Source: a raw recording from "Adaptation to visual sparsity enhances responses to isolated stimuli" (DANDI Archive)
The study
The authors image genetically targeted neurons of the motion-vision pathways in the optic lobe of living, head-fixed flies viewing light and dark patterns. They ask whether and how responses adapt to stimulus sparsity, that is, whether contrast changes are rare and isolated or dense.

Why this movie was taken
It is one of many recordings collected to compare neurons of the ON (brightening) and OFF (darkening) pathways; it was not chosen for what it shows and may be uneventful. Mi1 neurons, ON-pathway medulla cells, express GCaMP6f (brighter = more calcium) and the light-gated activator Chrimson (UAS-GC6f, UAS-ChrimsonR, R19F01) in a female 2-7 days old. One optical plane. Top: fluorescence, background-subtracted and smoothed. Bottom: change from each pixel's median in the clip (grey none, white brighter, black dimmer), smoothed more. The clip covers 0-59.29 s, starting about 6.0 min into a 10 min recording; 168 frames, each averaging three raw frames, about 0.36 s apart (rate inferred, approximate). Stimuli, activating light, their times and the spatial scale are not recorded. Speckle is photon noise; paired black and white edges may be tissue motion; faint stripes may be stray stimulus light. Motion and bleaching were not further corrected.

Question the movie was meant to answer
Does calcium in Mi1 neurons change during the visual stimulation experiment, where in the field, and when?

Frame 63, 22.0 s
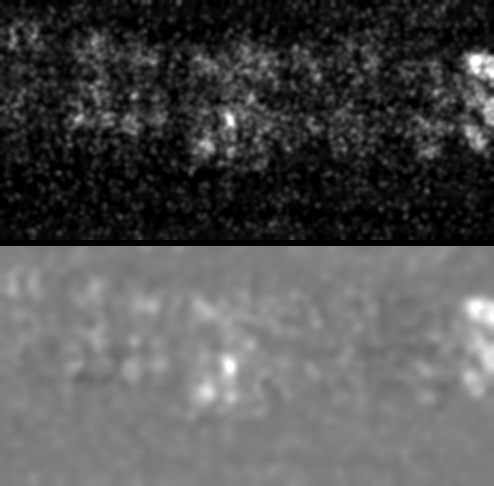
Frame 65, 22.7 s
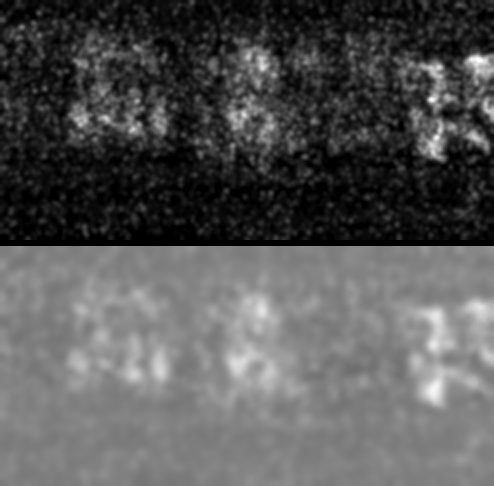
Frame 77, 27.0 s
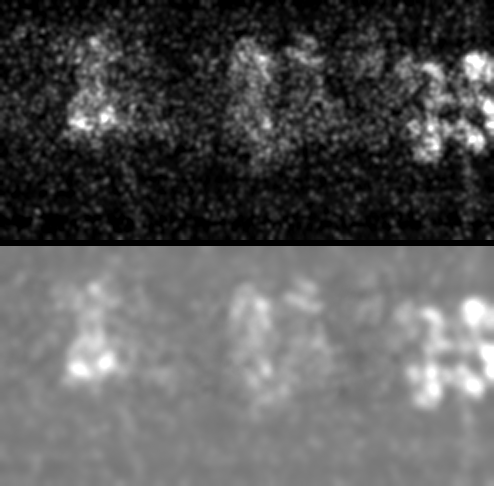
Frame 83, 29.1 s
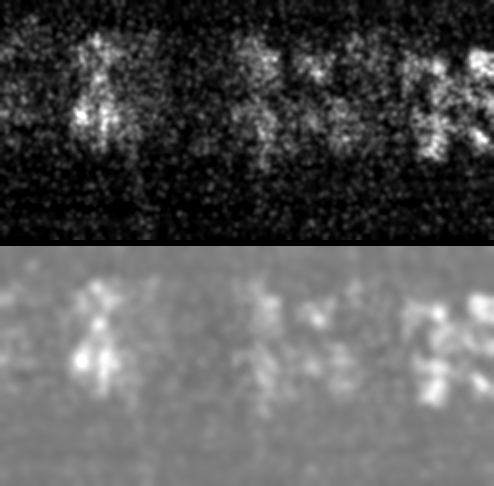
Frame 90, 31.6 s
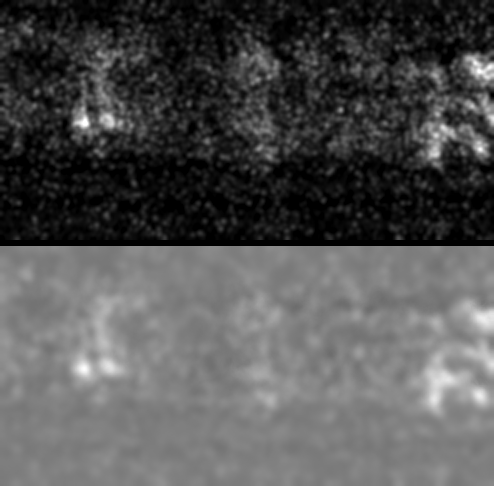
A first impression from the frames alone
Calcium persists for about 15 s in a few columns, but a broader rise fades within one period. Seen: from about 22 to 37 s a few column sets stay raised with only dips. The wider, more diffuse rise that began at 7.5 s has mostly gone by 13 s and almost entirely by 17 s, well before the next stray-light bands at 21.3 s. Known: GCaMP6f decays far faster than either duration, so both time courses need input. Inference: if display conditions lasted about 15 s, the broad response faded during its condition and the sparse one did not. This could be adaptation that depends on contrast density, or simply different stimulus content. Chrimson with uneven expression is another way to hold selected columns active.

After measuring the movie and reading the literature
Fly vision neurons: sustained versus fading calcium episodes
In one fly's motion-vision neurons, calcium in a few columns stayed raised through one 15-second display period, while a wider rise in the period before faded within seconds; a second fly without the light-gated activator also held a 15-second plateau on a matching clock, so the activator is not needed, but what the display showed is unknown.

Mi1 cells carry brightening signals through the fly medulla. What cannot be tested comes first: the stimuli, activating light and other nine minutes are not available, and there is one episode of each kind in one fly. The time courses are therefore seen; their cause is inferred.

The two time courses are real. Stray-light bands or clipped frames at 6.4, 21.3, 36.2 and 51.5 s divide the minute into epochs of about 15 s. A wide rise begins about a second after the first and fades; a patchier rise begins at the second and lasts until the third. Field retention late in the epoch is 0.07 against 0.62. Of 24 column bins, 19 responded in both episodes and 19 of 19 retained more in the second, so the difference is not one between two sets of columns.

The first description needs narrowing. Only the left pair is nearly flat (20.2 to 18.6 units above quiet); the other three named sets lose 39-57%. One spot behaves in reverse, holding for 8.5 s in the broad episode and 1.1 s in the sustained one. The spatial contrast is moderate (participation 0.79 vs 0.62). With no baseline subtracted retention is 0.44 vs 0.77. Frame averaging, the one-minute excerpt and display scaling do not create the contrast: shifts are at most 0.6 enlarged pixels and saturation at most 2.4% in any set measured. The excerpt does hide whether it repeats.

Chrimson is not needed for so long a plateau. In rec_16123844, a fly without it, calcium stays up from 441.9 to 456.8 s without decay, and 4 of 4 large transitions fall within 0.8 s of this clip's 15 s grid. That supports a shared display clock, though the 8 overlapping frames are uninformative and that plateau is field-wide, not patchy.

I put different display content at about 75%, density-dependent adaptation at about 15% and uneven Chrimson at about 7%. A field-wide response that does not fade in the second fly weakens, but does not exclude, the idea that dense responses fade and sparse ones last. I also considered that the broad rise was a return to a blank field; 0 of 3 other putative gap onsets show such a rise, so I do not claim it.

The pair repeats in 0 of 5 other movies, four of which show another, pulsed part of the protocol. The source abstract reports adaptation to sparsity, not this trace; its text was not available. The nearest paper opened, PMC8967382, shows transient and sustained components in L1, a main Mi1 input, and cites fast contrast adaptation in Mi1. What remains is an ordinary, stimulus-linked example.

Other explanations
(1) Adaptation that depends on contrast density (the reader's reading), about 15% as main cause. For: 19 of 19 bins retain more in the second episode, so the same columns behave differently; the study concerns sparsity. Against: in 1 of 1 comparable other flies a field-wide response does not fade (retention 1.16); one spot fades in the sustained episode; density was not recorded. (2) Chrimson with uneven expression, about 7%. For: genotype; the patchy pattern here vs field-wide without Chrimson (participation 0.62 vs 0.92). Against: a plateau occurs without it; 3 of the 4 persistent sets respond and fade in the episode before. Its role in which columns respond is untested. (3) Motion, focus, bleaching, saturation or processing, about 2%. Against: shifts <=0.6 px, saturation <=2.4%, background change <0.5 units. (4) Spontaneous or state-related activity, about 1%. Against: onsets follow the bands. For: there is one episode of each kind, so locking is shown by few events.

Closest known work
Nearest opened: PMC8967382 (passages). L1, a main input to the ON pathway, gives a transient plus a sustained luminance-dependent calcium component, shown with staircase and 10 s full-field flashes; it also states that Mi1 adapts strongly and almost instantly to contrast (citing Matulis et al. 2020). Same: fading and sustained calcium over about 10 s in the ON pathway. Differs: L1 rather than Mi1, known stimuli, no column pattern. What is left as new: only a Mi1 example with both time courses in the same columns under unknown stimuli, which establishes no new principle. PMC11450186 (passages opened): sustained luminance-sensitive L3 and Dm12; no Mi1 plateau in those passages. PMC7003801 (Matulis et al.; tried, not in the open collection; known only as a citation). PMC6079023 (not opened; abstract): Mi1 calcium during optogenetic L1 stimulation.

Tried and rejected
Drift or focus change, stray light and saturation as causes: rejected. Baseline choice: contrast survives three baselines but is weakest with none, 0.44 vs 0.77. Separate column populations: rejected. Chrimson as necessary for a plateau: rejected in one fly. Gap account of the broad rise: tested at 3 other putative gap onsets, 0 of 3 show a rise, so not kept as a claim. Clock match by direct correlation: 8 frames, uninformative; the 4 of 4 transition match is the only support. Folding over 10 min, and a stimulus-logged or Chrimson-free match of the same minute: could not be run.

